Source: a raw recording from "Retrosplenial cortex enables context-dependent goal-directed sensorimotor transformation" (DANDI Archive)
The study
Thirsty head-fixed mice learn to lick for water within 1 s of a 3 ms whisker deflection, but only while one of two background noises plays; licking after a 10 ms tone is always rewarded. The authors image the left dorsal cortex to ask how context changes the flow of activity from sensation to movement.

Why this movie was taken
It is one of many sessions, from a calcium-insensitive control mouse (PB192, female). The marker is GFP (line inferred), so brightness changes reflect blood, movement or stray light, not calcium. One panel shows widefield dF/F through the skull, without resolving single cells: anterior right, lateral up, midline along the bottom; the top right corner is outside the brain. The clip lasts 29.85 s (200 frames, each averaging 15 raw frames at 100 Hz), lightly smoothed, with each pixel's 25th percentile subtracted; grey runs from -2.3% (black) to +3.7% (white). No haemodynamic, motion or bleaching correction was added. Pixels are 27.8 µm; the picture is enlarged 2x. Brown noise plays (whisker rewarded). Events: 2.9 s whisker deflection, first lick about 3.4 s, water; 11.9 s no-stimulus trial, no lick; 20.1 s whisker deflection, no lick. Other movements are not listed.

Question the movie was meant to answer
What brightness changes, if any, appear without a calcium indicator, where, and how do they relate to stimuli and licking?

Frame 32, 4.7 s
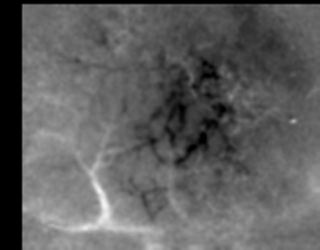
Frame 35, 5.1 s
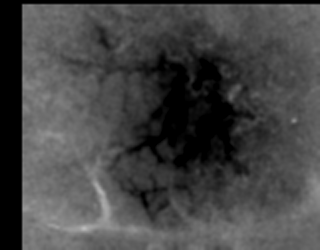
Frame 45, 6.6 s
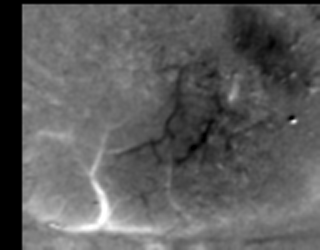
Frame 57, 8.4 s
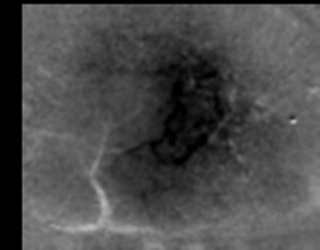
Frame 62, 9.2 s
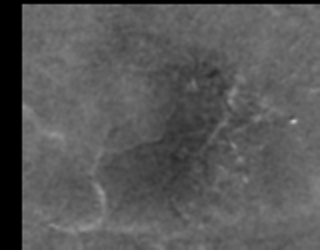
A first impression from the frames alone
Local branching dark response follows a lick trial without a calcium indicator and repeats with no listed stimulus. Seen: looping branches darken from about 4.35 s, merge with the tissue by 5.8 s, clear by about 7.5 s, then darken again at 7.8-9.0 s. Each filling follows by about 1.2 s a sustained bout with the same brain displacement (3.15 s and 6.6 s). The second whisker deflection, without a lick, gives no such network. Inference: arterioles dilate with mouth movement, swallowing or reward rather than whisker input. The second bout may be unlisted licking, since only the first lick is listed. An uncorrected calcium recording could show this as local suppression of mouth cortex.

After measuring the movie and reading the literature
Mouth-area blood vessels fill after licking
In two mice whose fluorescent marker cannot report nerve-cell activity, the cortex near the mouth area darkened about one to two seconds into each of six rewarded licking bouts, usually along branching vessels, which is best explained by a local rise in blood, an ordinary effect that uncorrected activity recordings can also contain.

The trigger cannot be settled here: lick times after the first, face video and reflectance are missing, and every sustained bout in the GFP clips was also rewarded. What can be settled is that the dark network is real, local and recurrent.

When a thirsty mouse licks, its mouth cortex works and blood follows. In this control clip, without a calcium indicator, looping branches over the approximate tongue and jaw areas darken 1.2 s after the brain begins to shift with the licking bout, with the tissue between them close behind. The same mask elsewhere gives nothing comparable, and a different baseline gives the same network. The merging into one black patch is partly display clipping. The network has not cleared by 7.5 s; it re-deepens on the same branches after a second, weaker displacement in the same direction. It is absent after the no-stimulus trial and after the whisker deflection without a lick.

The response repeats. All 6 of 6 rewarded licks in GFP clips, from two mice and three sessions, are followed by a local drop of 1.2-2.5%; 5 of 5 no-lick trials stay within 0.4%. One of the six is broad rather than branching. In the same mouse's other session, 3 of 3 bouts recruit the same vessels, after whisker or tone. In one GCaMP6f mouse, a calcium rise in the region precedes a dark branching network by about a second, without water, as neurovascular coupling predicts, though that mouse's later dips are not local.

Some measurements narrow the claim. Eight shorter displacements give weaker, variable changes (+0.4 to -1.2%); one without a listed lick is followed by a faint local darkening. A smaller local dip at 10.5 s follows no sustained bout, and another mouse's clip opens with a strong network of unknown trigger. The single unrewarded GFP lick gave little. Body-wide fluctuations contribute, since all regions dip somewhat. Displacement alone is unlikely, because the network deepens after displacement falls. That the branches are arterioles is inference; vessels lead tissue by about a frame.

The source paper reports that early sensory-evoked patterns are absent in GFP mice; it does not describe this later response, and the searched text has no haemodynamic terms. The nearest known work shows haemodynamic occlusion of GFP in behaving mice (PMC12119086); negative intrinsic signals about 1 s after a visual stimulus are known from a similar task (PMC8285666). What remains new is the place and trigger: mouth cortex after rewarded licking. It is an ordinary effect, useful as a warning about late negative signals in uncorrected recordings of licking.

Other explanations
1. Brain displacement or focus artefact as the network itself, about 5%. For: every strong filling follows displacement, and no motion correction was applied. Against: it deepens after displacement falls; the fully displaced frames before 4.35 s lack it; darkening lags even a 0.3 s displacement by 1.2 s.
2. Global arousal, vasomotion or systemic blood change: sole cause about 5%, contributor likely. For: all regions dip about 1%, every clip oscillates over 2-4 s, the first PB191 response is broad, local dips occur without sustained bouts, and the second main filling is only a re-deepening. Against: local excess in 6 of 6 rewarded bouts.
3. Whisker input, under 3%. Absent after 2 of 2 whisker deflections without a lick in GFP clips (PB192, PB200); present after 2 of 2 tone licks.
4. Reward, swallowing or oral sensation rather than movement, about 30%. All 6 strong GFP cases were rewarded and the 1 unrewarded lick was weak; only the single GCaMP clip argues that water is not needed.
5. Residual calcium sensitivity, autofluorescence or neural suppression, under 3%. The GFP line is inferred, but the pattern follows vessels.

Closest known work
Nearest: PMC12119086 (opened). Same: apparent GFP changes of about 1% in behaving mice, in two-photon and widefield, attributed to haemodynamic occlusion, tied to vessel cross-section, varying by region. Differs: visual and cingulate areas, locomotion and gratings; no lick response in the passages read; it names licking and chewing as drivers of brain movement.
PMC8285666 (opened): negative intrinsic signals about 1 s after a visual stimulus in RCaMP and tdTomato mice in a whisker-to-lick task. Differs: visual cortex; its orofacial suppression is early (about 170 ms) and also seen in firing rates.
PMC8802326 (opened; review): facial and body movements, even brief twitches, drive arterial dilation and blood volume. Differs: no GFP map of mouth cortex in the passages read.
PMC5759369 (opened): haemoglobin lowers green flavoprotein fluorescence when blood flow rises. Differs: no licking.
PMC7481125 (abstract only): evoked dilation spreads upstream to pial arteries.
Left as new: only the place (mouth cortex), the trigger (rewarded lick bouts) and its vessel-resolved single-trial visibility through the skull.

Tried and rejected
Withdrawn on re-measurement: that brief displacements leave no trace. One of the two in PB192's other session is followed by a faint local darkening. Displacement as sole cause: template against network time course. Chance texture: 189 shifted masks. Baseline subtraction: pre-lick baseline gives the same network. Clipping: quantified, explains part of the merging only. Vessel-before-tissue lag as proof of arterioles: not decisive. Whisker-driven response: not supported by no-lick deflections. Purely global dip: rejected by local excess, except that PB191's first response is broad. Searches for a lick-specific vascular paper found none among openly licensed abstracts, a weak negative.

